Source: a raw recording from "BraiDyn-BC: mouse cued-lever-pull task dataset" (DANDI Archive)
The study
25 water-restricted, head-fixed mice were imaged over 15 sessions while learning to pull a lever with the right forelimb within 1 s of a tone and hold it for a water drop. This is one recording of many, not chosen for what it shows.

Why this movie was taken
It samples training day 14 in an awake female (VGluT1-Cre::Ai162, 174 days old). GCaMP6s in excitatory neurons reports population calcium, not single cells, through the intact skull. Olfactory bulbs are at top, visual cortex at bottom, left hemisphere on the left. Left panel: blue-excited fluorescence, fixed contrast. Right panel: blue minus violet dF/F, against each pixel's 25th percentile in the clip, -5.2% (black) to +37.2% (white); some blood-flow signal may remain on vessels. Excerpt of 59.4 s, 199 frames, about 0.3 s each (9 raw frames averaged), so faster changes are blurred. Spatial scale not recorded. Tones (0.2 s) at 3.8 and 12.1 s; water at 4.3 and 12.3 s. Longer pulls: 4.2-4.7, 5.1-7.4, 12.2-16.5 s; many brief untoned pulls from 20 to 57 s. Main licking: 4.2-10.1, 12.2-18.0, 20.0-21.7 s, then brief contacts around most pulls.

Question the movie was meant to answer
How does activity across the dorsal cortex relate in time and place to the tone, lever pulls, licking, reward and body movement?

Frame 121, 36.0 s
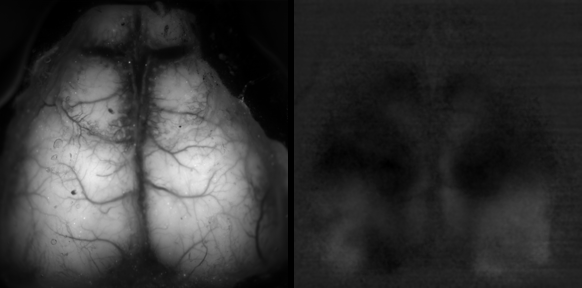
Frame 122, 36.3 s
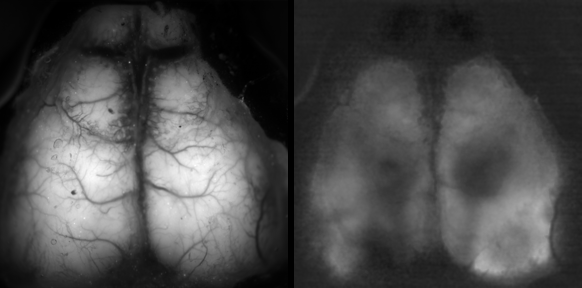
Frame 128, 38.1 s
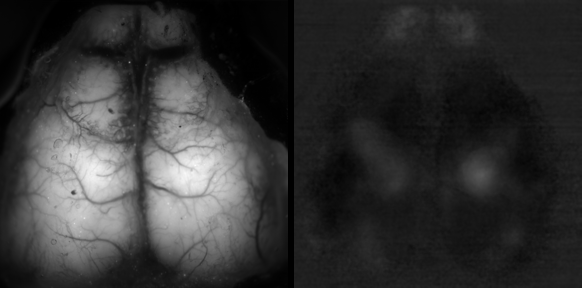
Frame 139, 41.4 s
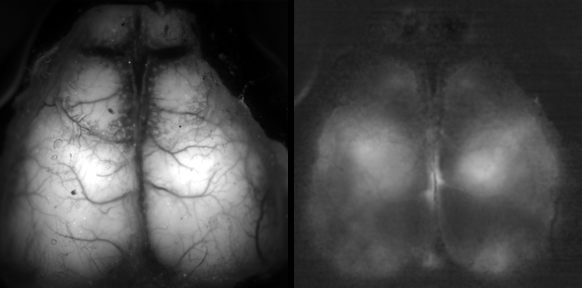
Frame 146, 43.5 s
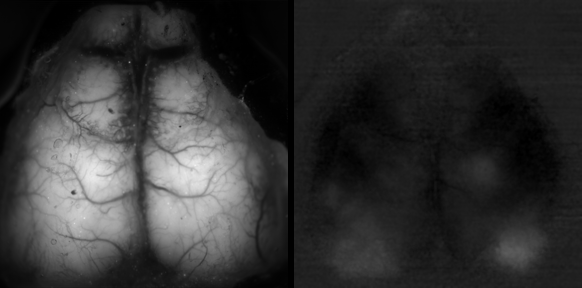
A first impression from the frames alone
Medial frontal and posterolateral cortex behave as one module that is alternately a paired peak and a paired hole. At 55.2 s the medial frontal foci and both posterolateral patches are the brightest cortex while the limb territories are troughs. At 50.1 and 57.6 s the same two sites are low together, inside active limb and anterolateral cortex. At 35.4 s the posterolateral member is mostly on the left, with weak medial frontal foci and no listed pull. Whisker somatosensory and whisker motor cortex are known to be reciprocally connected, so I infer a whisker network that is released during stillness and turned down when limbs or mouth are engaged. The notes treat these sites separately and do not explain why they invert together.

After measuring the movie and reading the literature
Whisker-like touch and motor areas flash together
In six one-minute clips from four mice, a patch at the position of whisker touch cortex and one at the position of whisker motor cortex rose and fell together, a well-known pairing; whether the pair is ever switched off while the limbs move was not shown.

What could not be tested comes first: no whisker video, atlas registration, full frame rate or whole session was available, so 'whisker network' is inferred from position, and 'turned down' has no direct test.

The mouse cortex has a whisker touch map far to the side and whisker motor fields near the front midline. The first reader saw two patches in those positions bright together at 55.2 s and dark together at 50.1 and 57.6 s. Those frames are confirmed: both sites at 20-24 % with limb near -3 %, then 0-2 % with limb at 12-21 %. The 35.4 s example is weaker, its left peak lying away from the 55.2 s site.

The coupling holds in 6 of 6 clips from four mice. In the main clip r=0.92, 0.81 without the global signal, 0.90 for local contrast (best shifted value 0.40), and it survives excluding bursts. Two earlier sessions of this mouse agree. In three other mice the same-side pairing beats a shifted null in 6 of 6 hemispheres, the opposite-side pairing in 2 of 3 mice. Uncorrected blue gives the same r; light scatter or averaging could not join sites so far apart while skipping the cortex between, but 0.3 s averaging hides their order, and one minute of a 30-minute session may not be typical.

'Alternately a peak and a hole' against limb is narrower than claimed: limb cortex was below its median in 11 of 35 bursts, and the pair's raw correlation with limb is positive in 3 of 3 clips. Bursts within 0.3 s of a pull onset number 4 of 7, 3 of 13 and 6 of 15, above chance in two of three clips, while only 24 of 55 pulls have a burst. So they are partly linked to movement, neither purely stillness nor tightly pull-locked. The pair leads limb in only one of three clips.

Holes are real as low local contrast, and this contrast falls with body load in 3 of 3 clips, largely because limb cortex rises. The pair itself does not fall significantly below its quiet level in any of three clips; it is higher on day 5, and trends lower on day 3. Return to rest is therefore likelier than suppression, about 60%, not established.

The source paper reports that secondary motor cortex returns quickly to baseline after pull onset while limb areas stay slightly raised. Bilateral barrel-motor co-activation is established (PMC5328594; PMC4909937). The finding is a clear example of a known pair; what remains is a modest, one-mouse description of its timing. Aligning full-rate traces to the face video would decide whether unpulled bursts are whisking.

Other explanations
(1) First reader's account: a whisker network released in stillness, turned down during limb/mouth use. For: local contrast falls with body load (r -0.68, -0.88, -0.81; 30 bins each); 55.2 s has low load and no pull; pair signal correlates weakly negatively with load in 2 of 3 clips (-0.15, -0.39; +0.14 in the main one); PL is lower during limb activity on day 3 in the stricter definitions; several bursts have no listed pull. Against: limb cortex itself tracks load (0.71-0.83), raw pair-limb correlation is positive in 3 of 3, onset locking, no significant drop below rest. About 20%.
(2) A broader frontal/facial movement burst, not whisker-specific: MF also follows anterior frontal (0.75; 0.69 and 0.68 in the other sessions). PL does so less (0.46, 0.20, 0.00). Cannot be separated without face video. About 35%, compatible with the best explanation.
(3) Blood flow, subtraction or global-signal artefact: coupling survives in uncorrected blue and without global-signal removal. About 2% for the coupling; subtraction modestly deepens some holes.
(4) Aberrant population events in this transgenic line: authors report none and the onset link argues against, but 0.3 s bins and bursts without pulls leave about 5%.

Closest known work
Nearest opened: PMC5328594 (Xiao 2017; passages): spikes of barrel-cortex neurons map onto barrel and motor cortex of both hemispheres, a consensus network attributed to axonal projections, with return to baseline or 1-2 s depression. Same: bilateral barrel-motor pair. Differs: spike-triggered, mostly quiet or anaesthetised, no lever.
PMC4909937 (Murphy 2016; passages): barrel seeds in awake GCaMP6s mice give motor-cortex islands; hindlimb seeds give different ones. Same measurement as here; no peak/hole analysis.
PMC8285666 (Esmaeili 2021; passages): wS1, wS2, wM1, wM2 excited together by a whisker stimulus; suppressed area is tongue/jaw.
PMC7332290 (passages): midline and lateral barrel activation in rewarded licking trials.
PMC6608481 (Vanni & Murphy 2014; not in the collection, title seen in the source's references): reciprocal somatomotor connections.
PMC5798595 (abstract only): whisker movements from many sensorimotor sites.
Left as new: only the description of the pair's weak pull-onset locking and contrast lows in this task, in one mouse.

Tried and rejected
Withdrawn on recheck: that the pair leads limb (1 of 3 clips); that lying within 1 s of a pull is strong evidence (chance already gives about half); that holes are clearly at or above rest (CIs include zero in 2 of 3 clips); earlier onset p-values left out a few onsets and were redone with all. Anticorrelation with limb after global-signal removal (-0.58) was not used, raw r is positive. Few-event explanation rejected by thresholding. Seven-component NMF undecided: both sites share a component on day 3, but in the main clip PL and MF are largely split. Could not be run, all named by the first reader: Allen registration, full frame rate, whole session, whisker video.

